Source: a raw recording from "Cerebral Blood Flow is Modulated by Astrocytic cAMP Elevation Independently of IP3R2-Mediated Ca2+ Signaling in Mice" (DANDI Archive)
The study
Astrocytes wrap the brain's blood vessels. The authors ask whether raising astrocyte cAMP changes vessel diameter, and whether this needs calcium release through the IP3 receptor type 2 (IP3R2). bPAC, a bacterial enzyme that makes cAMP under blue light, was expressed in mouse cortical astrocytes by AAV. Wild-type and IP3R2 knockout mice are compared.

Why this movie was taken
It is one of many recordings of the astrocyte cAMP indicator Pink Flamindo (brighter as cAMP rises; 560 nm excitation). Awake female IP3R2 wild-type mouse with bPAC, 14 weeks, somatosensory cortex from above, one-photon macroscope. Left: fluorescence, vessels dark, single cells not resolved. Right: smoothed change from the first 18 s (mid-grey none, white brighter, black dimmer; ±14.5%). Blue light at 18.9 to 19.9 s; the even flash then is light leaking into the camera. The clip is an excerpt, raw frames 231-830 of 1600 at 5 Hz, four averaged per frame (0.8 s), 0 to 119.2 s. Blood volume, movement and bleaching also alter brightness; motion and bleaching are uncorrected. Scale not recorded; the view may be rotated or mirrored. It was not chosen for its content and may be uneventful.

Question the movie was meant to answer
Does Pink Flamindo brightness over the cortex change after the blue-light pulse, and if so when, where and for how long?

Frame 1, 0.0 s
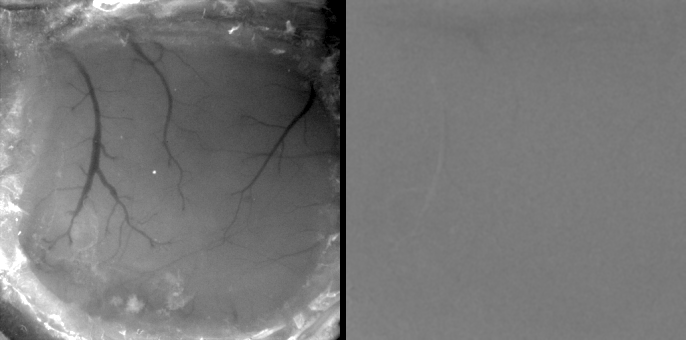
Astrocytes in this awake mouse's somatosensory cortex tile the tissue, and their endfeet wrap the vessels running through it, placing them between neurons and blood flow. Normally, receptors for signals such as noradrenaline or adenosine drive their adenylyl cyclases to make cAMP, which acts through PKA and Epac until phosphodiesterases break it down. Here bPAC bypasses the receptors: blue light will make it convert ATP to cAMP inside the astrocytes, and Pink Flamindo should brighten if their cAMP rises. This wild-type animal keeps IP3R2, the main route for calcium release from the astrocyte endoplasmic reticulum, so any calcium-dependent step downstream remains available.

The astrocytes are at rest, 19 s before the pulse. The cortex between vessels sits at an even mid-grey in the change map, so pooled astrocyte cAMP is close to its baseline average, with no local hotspot. Surface vessels stand out because haemoglobin absorbs light. The trunk and one branch of the largest vessel are slightly brighter than their baseline, so they probably hold a little less blood, perhaps through a small spontaneous change in calibre, although slight brain movement could do the same. That faint line follows the vessel, so it should not be read as astrocyte cAMP.

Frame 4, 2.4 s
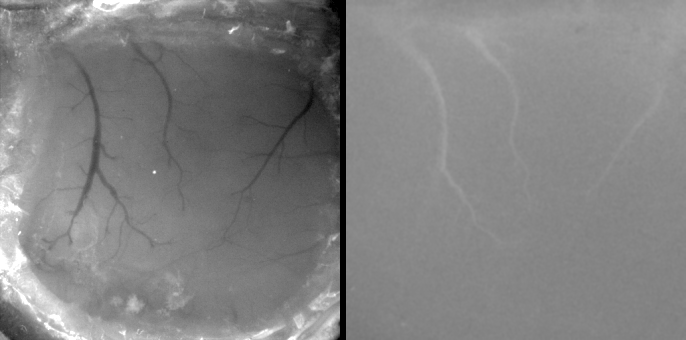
The cortical vessels probably lose some blood here, spontaneously, about 16 s before the blue pulse, so bPAC cannot be the cause. The brightening first seen along the largest vessel spreads to the two other large vessels by 1.6 s and is stronger by 2.4 s, when the vessels' contrast against nearby tissue is about a tenth lower. With less haemoglobin in the light path, more fluorescence escapes, and the effect is greatest over the thickest columns of blood. In awake mice, blood volume often shifts within seconds with arousal, movement or slow changes in vessel tone; no behaviour is recorded here to tell which.

Tissue between the vessels brightens by only about 1 to 1.5%, while the margin beyond one edge of the cortex brightens by nearly 3%. A drop in capillary blood volume could lift the cortex but not that margin, so brain or head movement probably contributes. One daughter branch of the largest vessel also fades while its sister brightens. Arousal-driven noradrenaline raising astrocyte cAMP is possible but not shown. The baseline therefore already fluctuates, and any later cAMP rise must be judged against that.

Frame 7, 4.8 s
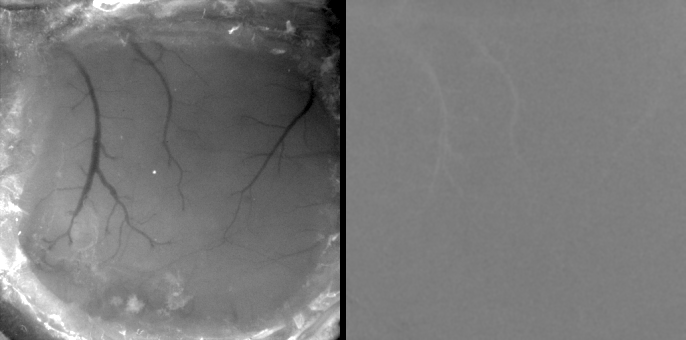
The blood-volume dip reverses by itself, and the cortex is back near its resting state 14 s before the pulse. At 3.2 s the brightening is strongest around the ends of the vessels nearest one window edge, and it extends onto the margin outside the cortex, which gains about 5% against 1 to 2.5% in the tissue. Loss of cortical blood cannot brighten that margin most, so a movement of the brain or head probably accompanies the dip. The brightening then weakens, and by 4.8 s the tissue is again close to baseline, with only faint lines left over the two neighbouring large vessels. Those vessels have probably refilled most of the blood they lost, as arterial tone or arousal settled.

The tissue loses most of its remaining excess within about a second. That favours blood or movement over astrocyte cAMP, which phosphodiesterases would probably clear more slowly, though this movie cannot test that. One daughter branch of the largest vessel stays darker than baseline through 4.0 s while its sister is brighter, which also points to movement, and by 4.8 s the two match. Pooled astrocyte cAMP shows no sustained change.

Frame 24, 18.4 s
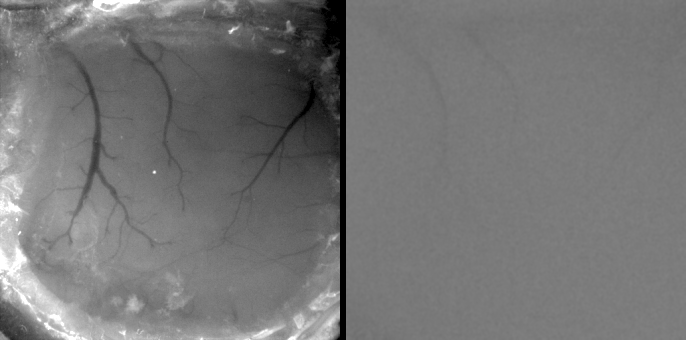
The large vessels pass from holding slightly less blood than their average to slightly more, and this mild refilling waxes and wanes up to the end of the baseline. Their bright lines turn faintly dark by 7.2 s, vanish around 9.6 s, return most clearly at 11.2 s along all three large vessels, and persist weakly to 18.4 s. Spontaneous changes in vessel tone are the likeliest cause, with small brain movements contributing. Because the reference average includes the early blood-volume dip, part of this darkening is simply the other side of that fluctuation.

Tissue between the vessels ends very slightly dimmer, without a local patch. Slightly more capillary blood or bleaching of Pink Flamindo would explain this; a small fall in astrocyte cAMP cannot be excluded. No sustained cAMP rise appears before bPAC is activated, so the astrocytes approach the pulse near baseline, and a light-evoked response would have to exceed these small swings.

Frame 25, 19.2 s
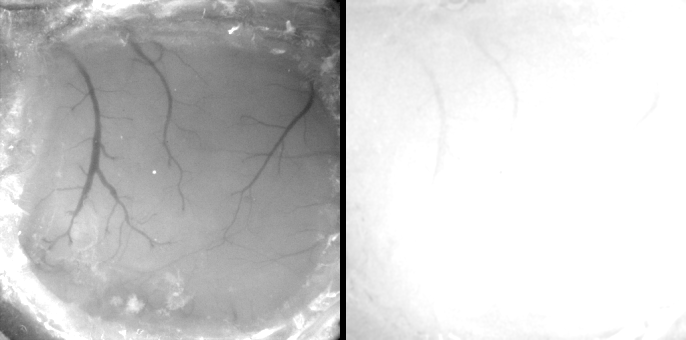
Blue light now reaches the cortex, and bPAC in the astrocytes should be starting to convert ATP to cAMP, but this frame cannot show it. In other work, bPAC's flavin domain responds to light in well under a second, and the enzyme stays active for roughly ten to twenty seconds afterwards, so cAMP synthesis would outlast the pulse.

The whole field brightens within one frame, bone margin included, and most of the change map saturates. That is the light leak, too abrupt and widespread to reflect cAMP accumulation in astrocytes. The weaker relative gain toward one side probably reflects uneven blue light and a brighter starting signal, not less bPAC activity.

The three large vessels gain relatively less than the tissue beside them, probably because haemoglobin absorbs blue light strongly, on top of their slight pre-pulse darkening. This is not evidence of dilation. Any astrocyte response must be judged once the light is off.

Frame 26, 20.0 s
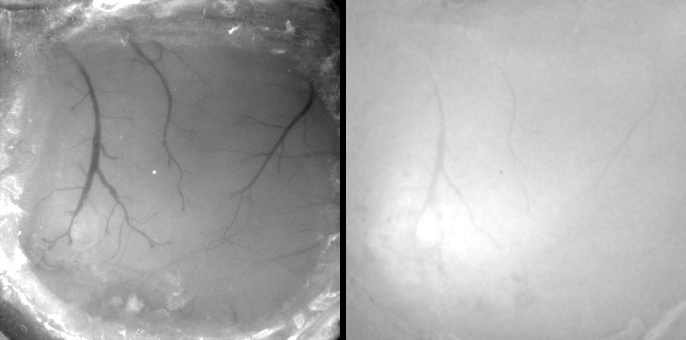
Astrocytes around the daughter branches of the largest vessel are probably already accumulating cAMP, as a local Pink Flamindo increase of about 14 to 15% stands out when most of the flash fades. The patch is brightest beside the ends of these branches and grades smoothly into neighbouring cortex. bPAC or indicator expression may be highest there, or more blue light may have reached those cells.

Brightening elsewhere is about 8 to 10% over most cortex and 5 to 7% at the bone margin. Leaked light remaining in this averaged frame could account for much of the margin, but the higher cortical values suggest that astrocytes beyond the patch also contribute. Leak alone poorly explains the patch, because added light should give a smaller percentage gain where fluorescence starts bright. Blood loss also fits poorly, since the branches stay darker than surrounding tissue instead of brightening as in the early dip.

A photochemical effect is the other candidate. In other work, blue light briefly brightened the related mApple indicator R-GECO1, with a half-life of a second or less (PMC3586699), whereas Pink Flamindo without bPAC responded little (PMC5544736). Persistence in darkness would favour cAMP synthesis by still-active bPAC; decay within seconds would favour photochemistry.

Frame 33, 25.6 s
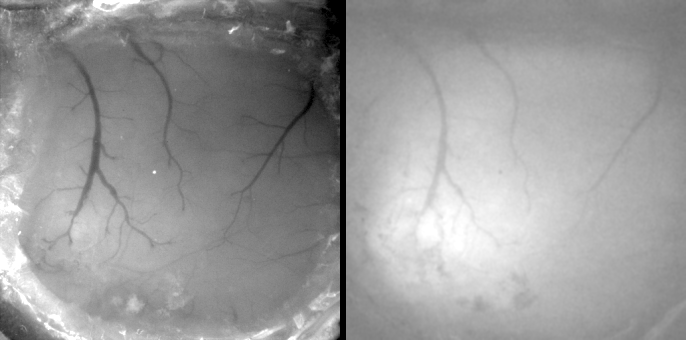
Astrocytes around the daughter branches of the largest vessel probably hold raised cAMP in darkness. The change map saturates over the patch, but the fluorescence itself does not: it is highest at 21.6 s, 15 to 16% above baseline and under 2 s after the light, and is still about 15% at 24.8 s. That is too persistent for a photochemical effect lasting about a second and fits lingering bPAC activity. Cortex between the other vessels also stays about 8 to 9% up, while the bone margin falls to 1 to 2% by 25.6 s. The margin briefly brightens with the vessels at 20.8 to 21.6 s, as in the early dip, so movement probably adds to this early peak.

Blood changes separately. The large vessels brighten at 20.8 s, lose most of that contrast by 22.4 s, then darken from 24.8 s, until their contrast at 25.6 s is about 17% above baseline, twice any pre-pulse swing. Dilation is plausible, because tissue was just as bright at 24.0 s with hardly any darkening of the two smaller large vessels. Tissue dims alongside, so extra blood may be masking indicator signal as much as cAMP is falling.

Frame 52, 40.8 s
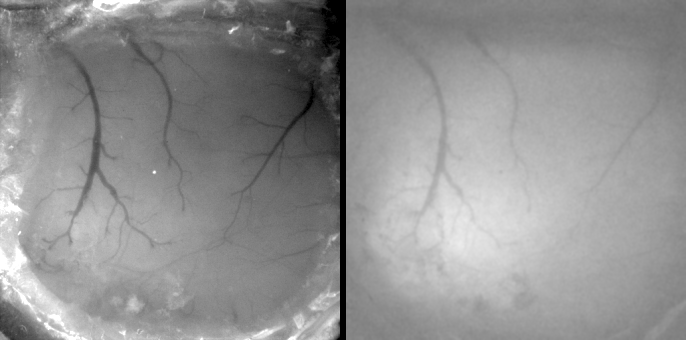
Astrocyte cAMP around the daughter branches of the largest vessel probably holds on a plateau and then starts to fall. The Pink Flamindo patch is about 15% above baseline at 26.4 s and still 14% at 32.8 s, 13 s after the light, then declines unevenly to 13% at 40.0 s and 10 to 11% at 40.8 s. Much of the cortex between vessels stays raised too. This persistence strengthens the case for continued synthesis by bPAC over a brief photochemical effect. As bPAC returns to its dark state, phosphodiesterases would outpace it; bleaching may add to the decline. The cortex around the end of one daughter branch, at first as bright as its neighbour, begins to fall faster.

The large vessels stay darker against their surroundings than before the pulse in every frame here, by roughly 8 to 19%, waxing and waning on top. More blood, perhaps a mild sustained dilation, would explain this, although brighter tissue can itself deepen a vessel's shadow. Their apparent widths rise by only about 2%, near the measurement noise, so dilation is not established. At 36.0 s movement probably contributes. The sudden tissue dimming at 40.8 s comes as the vessels darken strongly, so part of it is blood masking the indicator.

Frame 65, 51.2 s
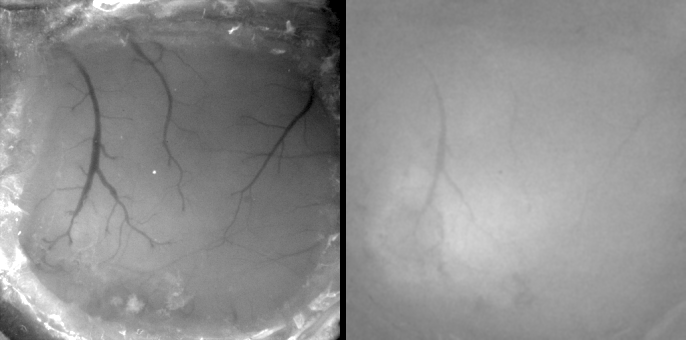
Astrocyte cAMP around the daughter branches of the largest vessel is probably declining, although Pink Flamindo remains about 9% above baseline 31 s after the light ended. The patch rises and falls with blood in opposite phase: it rebounds to nearly 13% at 44.0 s as the dark vessel lines fade, drops below 10% at 45.6 s as the vessels darken, rebounds to 12% at 47.2 s when their extra darkness vanishes, and dims again to 51.2 s. These quick rebounds are likelier loss of blood than new cAMP synthesis. Yet each rebound is lower than the last, even though the vessels mask less at 47.2 s than at 44.0 s, so blood alone does not explain the fall. Phosphodiesterases outpacing fading bPAC activity fits, with bleaching contributing.

Cortex around the end of one daughter branch has fallen further than its neighbour, across an abrupt edge. The edge stays in one place and appears in the same place in another recording from this mouse, so movement does not create it; a fixed difference in the tissue above, or in bPAC or indicator expression, may.

All three large vessels darken again between 48.8 and 51.2 s, so they still tend to hold more blood than before the pulse, with the brief break at 47.2 s.

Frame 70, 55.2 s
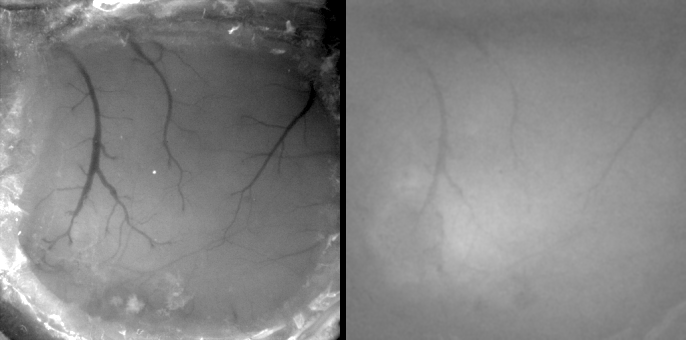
Blood volume swings rapidly in the cortical vessels while astrocyte cAMP probably continues its slow decline. By 52.0 s the dark line over the largest vessel has gone, and the upper parts of it and its neighbour are faintly brighter than their surroundings through 52.8 s. Cortex brightens at the same time, so a brief loss of blood, perhaps with movement, is likelier than renewed cAMP synthesis. The tissue is then still 5% or more above baseline while vessel contrast is at its resting value, so bright tissue alone does not make the vessels look dark. From 53.6 s the vessels darken again, all three clearly by 55.2 s, and the tissue dims with them. Refilling together suggests a shared change in arterial tone or arousal; the bone margin dims as well, so movement may add to it.

The Pink Flamindo patch beside the daughter branches shrinks and dims to about 7%, half its early height, 35 s after the light. Because blood is now masking signal, this fall overstates any loss of cAMP. The patch's abrupt border persists when the vessel lines vanish, so blood in the large vessels does not create it.

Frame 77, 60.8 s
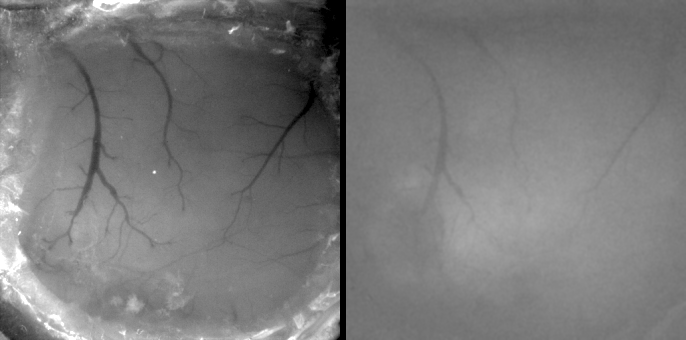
Cortical blood volume goes through another brief fall and refill while astrocyte cAMP probably keeps declining. The dark lines over all three large vessels weaken from 56.8 s, are almost gone at 59.2 s, and return by 60.8 s, most strongly over the largest vessel. The roughly 6 s between the two dark phases is compatible with spontaneous vasomotion or arousal swings. One daughter branch fades before its sister at 56.8 to 57.6 s, so movement contributes. Averaged over these swings, the vessels remain only slightly darker than before the pulse, so whatever extra blood they held is dwindling along with the indicator signal.

The Pink Flamindo patch barely rebounds when the vessel lines vanish. At 59.2 s it is dimmer than at 55.2 s despite apparently less blood masking it, which strengthens the case for a real loss of indicator signal, through cAMP breakdown or bleaching. By 60.8 s refilling dims the tissue further. The patch still exceeds baseline by about 4%, 41 s after the light, but cortex across its abrupt border is near baseline.

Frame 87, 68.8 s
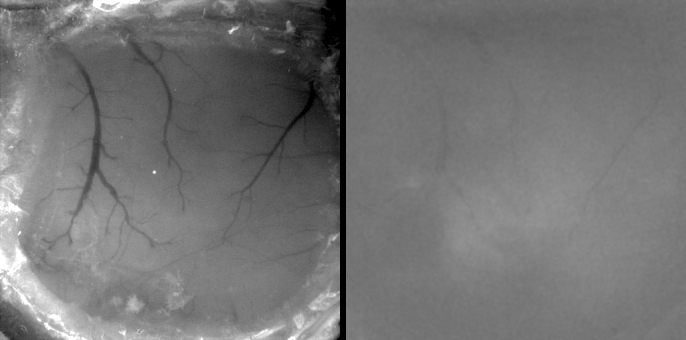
Astrocyte cAMP beside the daughter branches is probably nearing its resting level, about 49 s after the light. The Pink Flamindo patch stays near 4% until about 66 s, then drops to 1.4% by 68.8 s. That last step is shared by the whole field, bone margin included, so much of it is blood or movement and not cAMP breakdown. Across the interval, though, the patch loses contrast with its surroundings, and the large vessels hold less excess blood than at 60.8 s while the tissue is dimmer. Uniform bleaching would lower patch and surroundings together, so this favours phosphodiesterases clearing cAMP, while cortex near the far window edge slipping below baseline may reflect bleaching.

Blood volume makes another spontaneous-looking swing. Dark lines over the vessels vanish by 64.8 s, the largest vessel and its neighbour turn brighter than baseline by 65.6 to 66.4 s, and faint dark lines return by 68.8 s. At 67.2 s only the lower part of the largest vessel and one daughter branch are clearly dark, so movement probably contributes. The vessels now swing about their pre-pulse contrast, so any extra blood they carried after the pulse has gone.

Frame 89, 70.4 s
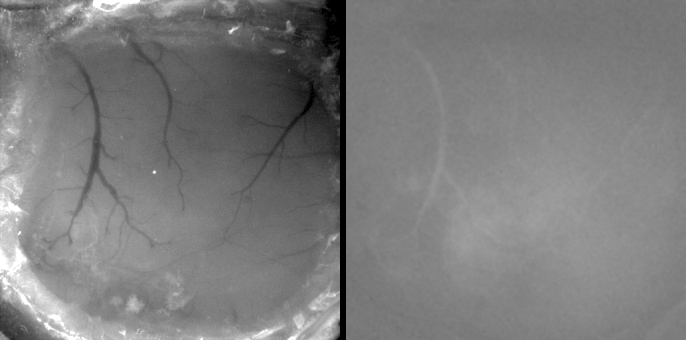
The large cortical vessels probably lose blood abruptly, with most of the change falling within 0.8 s, about 50 s after the light pulse. The faint dark lines have almost gone by 69.6 s. By 70.4 s the largest vessel and both daughter branches are brighter than baseline, and the other two vessels faintly so. The daughter branches change together, and no dark edge flanks the bright line, so a fall in blood volume is likelier than sideways movement. It resembles the dip before the pulse, so a spontaneous shift in tone or arousal suffices, without bPAC.

Cortex brightens at the same moment, including beyond the patch's abrupt border, which softens. Astrocytes are unlikely to raise cAMP so fast and so widely in darkness; less haemoglobin probably unmasks Pink Flamindo. The patch still exceeds its surroundings, so blood probably made cAMP look closer to rest at 68.8 s than it was, and a small residue may remain.

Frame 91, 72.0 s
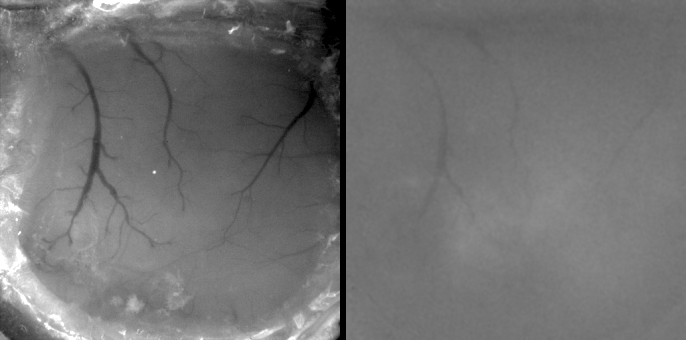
The large cortical vessels refill as quickly as they emptied, so the blood loss at 70.4 s was a brief swing and not a lasting constriction. The bright line over the largest vessel has nearly gone by 71.2 s, and by 72.0 s that vessel, both daughter branches and the other two large vessels are darker than baseline. Their shared timing favours a change in arterial tone or arousal. Movement may add to it, since darkening also runs along the window edge by the neighbouring vessel's upper end.

Cortex dims in parallel, consistent with haemoglobin again masking Pink Flamindo. The most useful moment is 71.2 s, when the large vessels are near their baseline blood content: the patch beside the daughter branches still slightly exceeds baseline and its surroundings. That supports a small remaining rise in astrocyte cAMP about 51 s after the light, although capillary blood could differ from that in large vessels. By 72.0 s the patch is fainter, but this fall is too fast to read as cAMP breakdown.

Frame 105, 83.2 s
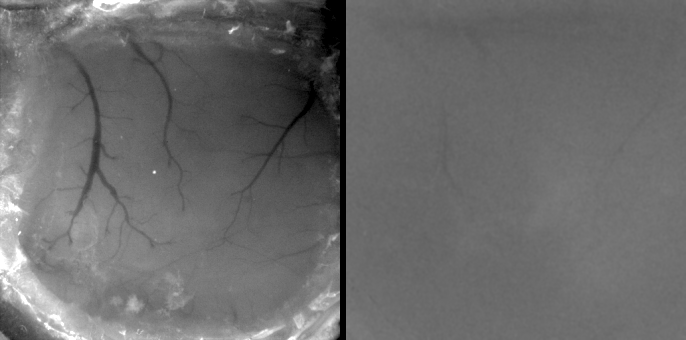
Astrocyte cAMP beside the daughter branches has probably returned almost to rest by 83.2 s, about 63 s after the light. At 73.6 s the vessel lines vanish and the Pink Flamindo patch still stands out, which supports the small residue inferred earlier. It weakens unevenly, remains visible at 79.2 s, and has nearly merged with its surroundings by 81.6 to 83.2 s. The vessels are less dark at 83.2 s than at 72.0 s, yet the patch is dimmer, so blood in the large vessels does not explain its loss. Loss of local contrast fits phosphodiesterases clearing cAMP. The wider cortex also slips slightly below baseline, probably through bleaching or capillary blood. A faint excess persists between the other two large vessels, so recovery may be uneven.

At 76.0 s the largest vessel's trunk and one daughter branch carry a bright line while the sister branch is faintly dark, favouring movement over shared blood loss. The vessels then weakly darken again, without sustained dilation.

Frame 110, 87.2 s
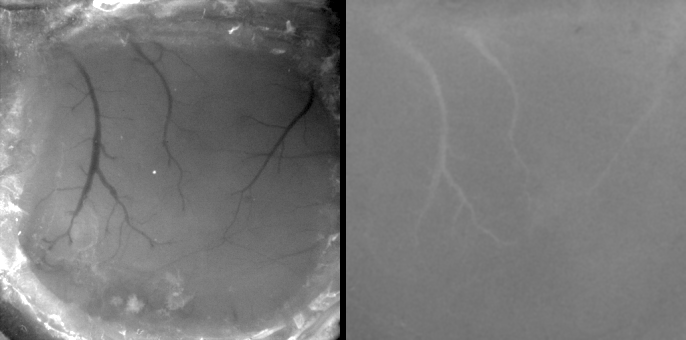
The large cortical vessels probably empty partly again, over about 2 s and 67 s after the pulse. By 84.8 s their dark lines are almost gone. Bright lines begin at the upper ends of the largest vessel and its neighbour at 85.6 s, and cover all three vessels and both daughter branches by 87.2 s. As in the pre-pulse dip, the brightening is strongest near the window edge where these vessels end and reaches the margin beyond the cortex, so a spontaneous fall in blood volume fits, with movement. Movement also shows at 84.0 s, when a bright edge runs beside a dark one on the largest vessel.

Cortex brightens too, as less haemoglobin masks Pink Flamindo, but the patch beside the daughter branches does not reappear, unlike in the similar dip at 70.4 s. That strengthens the case that astrocyte cAMP there is back near rest. Much of the tissue only regains roughly its baseline level despite the lower blood content, consistent with some bleaching. A faint excess of about half a percent over the former patch persists between the other two large vessels, so astrocytes there may clear the last of their cAMP later.

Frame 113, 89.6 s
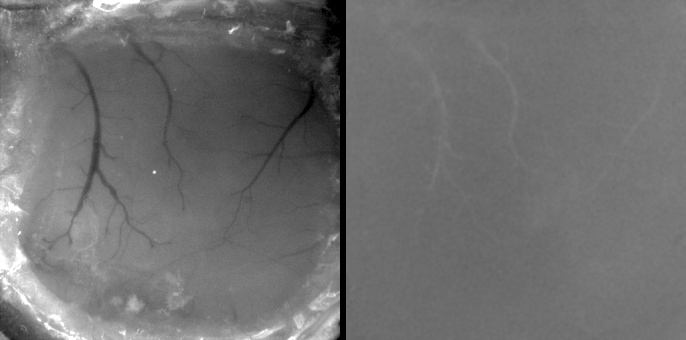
The large vessels regain only part of the blood they lost, if any, while astrocyte cAMP beside the daughter branches stays near rest about 70 s after the pulse. At 88.0 s the brightening peaks around the vessel ends near one window edge and over the margin there, as in the pre-pulse dip, so movement probably accompanies it. The vessel lines weaken by 88.8 s, but at 89.6 s the vessels are again less dark against their surroundings than before the pulse, most clearly the neighbour of the largest vessel, so lasting refilling has not occurred.

Cortex nevertheless dims widely, to 1 to 2.5% below baseline. A drop within 1.6 s is too fast and widespread for cAMP breakdown or bleaching alone; movement ending, a small shift in focus, or blood returning to small vessels would fit. Movement does contribute, because one daughter branch is the brighter at 88.0 s and its sister at 89.6 s. The Pink Flamindo patch does not reappear. A faint excess of about 1% lingers between the other two large vessels, compatible with slower clearance of cAMP there but too weak to assign to it.

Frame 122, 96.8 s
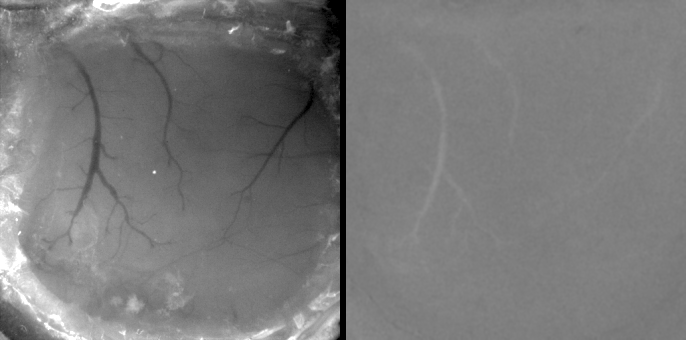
Blood in the large cortical vessels swings quickly back and forth while astrocyte cAMP stays near rest 77 s after the pulse. Their bright lines are strong again at 90.4 s, fade by 91.2 s and turn dark by 92.0 s, clearly over the largest vessel and both daughter branches. They lighten at 93.6 s, darken slightly at 95.2 s, and become bright within one frame by 96.0 s, remaining so at 96.8 s. Both daughter branches change together, favouring shared swings in blood volume, although movement may explain dark ends that linger on the largest vessel and its neighbour at 94.4 s. Reversals every two to four seconds fit spontaneous changes in tone, arousal or movement, not a lasting bPAC effect.

Cortex also brightens broadly by 96.8 s, back to about baseline, so much of its earlier dimming was reversible and probably reflected blood or focus more than bleaching. Less haemoglobin should make any raised Pink Flamindo signal easier to see, yet no distinct patch returns beside the daughter branches, which again supports cleared cAMP. The faint excess between the other two large vessels weakens and no longer stands out by 96.8 s.

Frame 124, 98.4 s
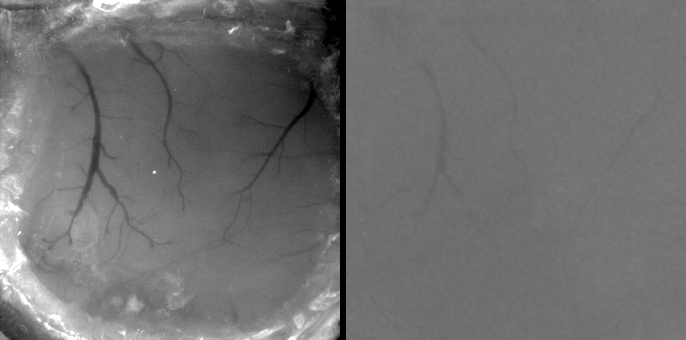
The large cortical vessels refill within about 1.6 s, reversing the blood loss at 96.8 s, some 78 s after the pulse. Their bright lines have almost gone by 97.6 s, leaving only a faint trace on the lower trunk of the largest vessel and one daughter branch. By 98.4 s all three vessels and both daughter branches are darker than baseline. This shared reversal again favours a swing in arterial tone or arousal, and its brevity gives no sign of a lasting dilation driven by bPAC.

Cortex dims widely in step with the vessels, by about 1.3% at 97.6 s and 2% at 98.4 s. Haemoglobin returning to small and large vessels together would fit, although a small focus shift could do the same. The drop is too fast for cAMP breakdown or bleaching. The Pink Flamindo patch beside the daughter branches stays absent even at 97.6 s, when blood in the large vessels is near baseline, consistent with astrocyte cAMP remaining near rest.

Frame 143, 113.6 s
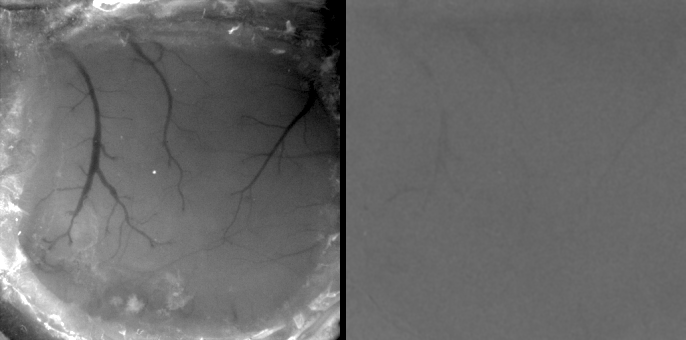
Cortical blood volume keeps swinging with no lasting change in the large vessels, while astrocyte cAMP probably stays near rest 94 s after the pulse. The largest vessel's lower trunk and daughter branches turn bright at 100.8 s, then the large vessels are mostly dark at 102.4 to 103.2 s. At 104.0 to 105.6 s, most clearly at 104.8 s, only the largest vessel's lower trunk and one branch are bright, while its neighbour is dark. That mismatch, like the one at 76.0 s, comes with a small sideways shift of the largest vessel, so movement explains it better than shared blood loss. All three vessels darken together at 107.2 and 111.2 s, as in shared refilling, and partly recover by 113.6 s.

Cortex ends dimmer than at 98.4 s, and stays dim as the vessel lines weaken, so blood in the large vessels does not fully explain it. The dimming also reaches the bone margin, so bleaching, focus or excitation drift is likelier than astrocyte cAMP falling below rest. The Pink Flamindo patch does not return.

